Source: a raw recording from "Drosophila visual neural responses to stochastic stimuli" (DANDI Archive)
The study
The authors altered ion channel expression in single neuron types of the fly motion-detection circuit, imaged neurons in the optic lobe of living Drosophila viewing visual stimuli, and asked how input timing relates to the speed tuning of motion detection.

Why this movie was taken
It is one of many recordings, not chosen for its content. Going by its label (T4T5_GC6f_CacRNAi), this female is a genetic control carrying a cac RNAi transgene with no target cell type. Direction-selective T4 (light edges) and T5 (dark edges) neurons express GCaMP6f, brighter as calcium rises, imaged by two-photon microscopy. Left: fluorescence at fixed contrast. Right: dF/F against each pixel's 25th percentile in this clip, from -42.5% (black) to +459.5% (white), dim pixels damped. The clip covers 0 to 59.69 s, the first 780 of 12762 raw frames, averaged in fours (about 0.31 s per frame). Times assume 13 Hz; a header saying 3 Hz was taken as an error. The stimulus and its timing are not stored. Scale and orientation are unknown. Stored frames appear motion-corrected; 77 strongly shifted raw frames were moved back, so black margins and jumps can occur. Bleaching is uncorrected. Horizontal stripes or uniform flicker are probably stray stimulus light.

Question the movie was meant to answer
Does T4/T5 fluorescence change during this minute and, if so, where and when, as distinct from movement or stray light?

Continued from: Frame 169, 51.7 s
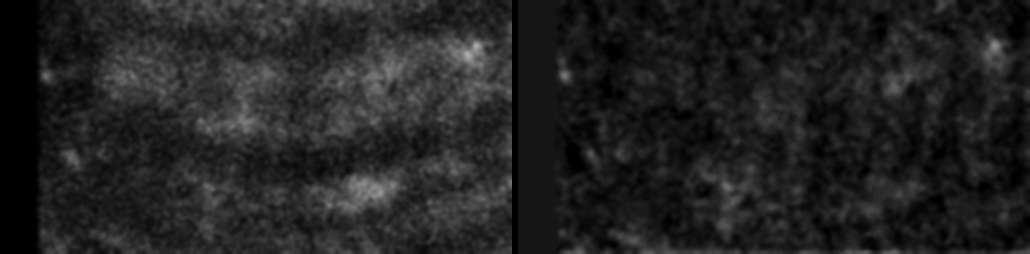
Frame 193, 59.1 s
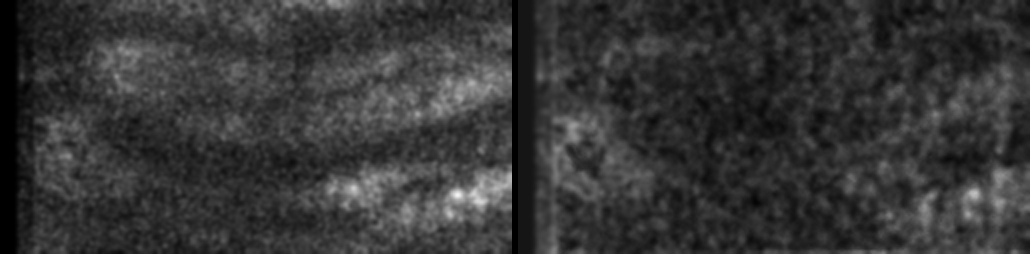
T4 and/or T5 neurons rest near baseline for about five seconds, then respond strongly again at the far end of the field just before the clip ends. From 52.9 to 56.6 s dF/F is low throughout, and the far upper-band spot fades away. From 57.2 s GCaMP6f rises in separate arbors along the far upper band, and by 57.8 s it is bright along both of that band's edges and in a compact lower group. The upper band's lower edge lights up much as it did at 8.6-8.9 s, so the same stimulus has probably returned to the same receptive fields. The tissue has barely moved.

An even background also begins to rise near 57 s, in bands and gaps alike, as it did near 8 s. It probably marks a brightening screen, and it explains why dF/F is raised even in the quiet strip by 59.1 s.

By 59.1 s the upper band has largely dimmed, while several processes in the lower band and the strip below it are active, including some nearer the margin, as lower spots were late in the first response. This gives no clear direction of travel.

At 59.1 s a ring-shaped profile appears beside the margin, where a curved process brightened at 10.2 s just before the first outward wave. It exceeds the even background, so it may be calcium in that structure, although tissue jitter in this frame leaves a plane change possible. The faint strands crossing the strip are not secure evidence of activity.

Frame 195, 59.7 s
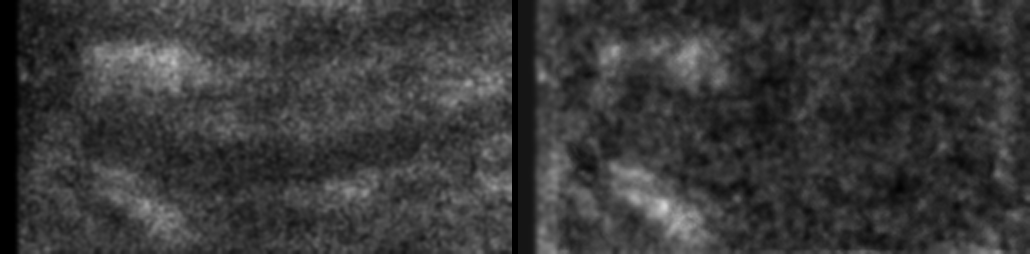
T4 and/or T5 neurons near the margin switch on as the far group falls silent, ending the clip with what looks like a repeat of the first wave at 10.2–11.1 s. By 59.4 s calcium is high at the upper band's near-margin end and in a compact patch of the lowest strip opposite. By 59.7 s both activities have moved away from the margin, the lower one as a long oblique strip. The tissue moves back toward the margin meanwhile, so displacement cannot produce this advance. An edge moving the same way as in the first wave is the likely cause, and the paired travel again supports matched visual maps with shared direction preference.

The even background keeps rising, as it did during the first wave, so this is again probably a light edge driving T4. The far-group response followed by this outward wave repeats the first sequence about 49 s later, with closely similar sites, as expected of a repeated stimulus and hardly of spontaneous activity.

The far processes fade by 59.7 s while the middle stays quiet, so no sweep toward the margin follows from them. The ring beside the margin gives way to the oblique strip, in the same order as the curved process and strip at 10.2–10.8 s. The ring was therefore probably this wave's beginning, although a plane change remains possible.

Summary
T4 and T5 neurons compare the timing of inputs from neighbouring points in visual space, and preferred motion raises their calcium. Here GCaMP6f shows banded neuropil that is mostly quiet, interrupted by ordered responses. Groups of processes switch on from 8 s. A wave then leaves the margin at 10.2 s and travels outward along the upper band and lowest strip until about 13 s. A weaker outward wave follows from 22.5 to about 26 s. From 32.9 to 36.6 s activity sweeps the other way, toward the margin, passing from the lower to the upper band, and a far group holds its activity at 36.9–38.5 s. A second sweep toward the margin runs from 45.8 to 48.9 s. From 57.2 to 59.7 s the first sequence repeats. The waves advance at about a fifth of the imaged width per second. A uniform background rises with the first outward wave and the first inward sweep, stays high between, and falls with the second of each pair. If it reports screen brightness, the rising phases probably drive T4 with light edges and the falling phases T5 with dark edges. Ordered recruitment fits edges crossing neighbouring receptive fields, with the circuit intact as expected of this control.

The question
Yes, fluorescence changes, in two separable ways. Stray light adds nearly the same brightness to bands and gaps: it rises at 8–13, 32–37 and from 57 s, stays high at about 13–21 and 37–46 s, and falls at 21–28 and 46–53 s. It more than doubles the signal in the dark strip and is not neuronal; other control flies show brightening and dimming at similar times. Neuronal rises follow the bands above this background and travel much farther than the tissue shifts, sometimes against them. The best evidence is at 10.2–12.9, 22.5–26, 32.9–36.6, 45.8–48.9 and 59.1–59.7 s; 0–7.7, 15–21, 42–45 and 52.9–56.6 s are mostly quiet. Paired marks beside the margin that follow tissue position reflect movement. The patches at 7.7 s remain ambiguous; the ring at 59.1 s probably began the last wave. The stimulus is inferred from stray light, so the T4/T5 assignment is provisional, and nothing here tests *cac* knockdown.

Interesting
1. The lowest strip carries the outward waves and the lower band the sweeps toward the margin, each during both brightening and dimming, while the upper band joins both. This fits neighbouring terminal layers with opposite preferences, each shared by T4 and T5, as known for the lobula plate (PMC5582866). Confidence is moderate: there are few waves, and both strips show brief activity outside this pattern. Moving edges in known directions, with subtype-specific GCaMP and anatomical stacks, would test it.

2. Some arbors outlast the motion. One process near the margin fades only by about 42 s after recruitment at 36.6 s, and a patch on the upper band's lower edge stays roughly 40% above its dark-period level through both bright periods. Persistent input, a sustained light response or slow clearance could explain this, and a focus change could contribute to the patch. Steady light steps with voltage imaging would separate these.

3. Thin neurites crossing the quiet strip brighten with active groups (35.1, 37.5, 49.8 s), possibly axons carrying calcium. Confidence is low, since plane changes could reveal them. Volumetric imaging with a calcium-insensitive red marker would decide.

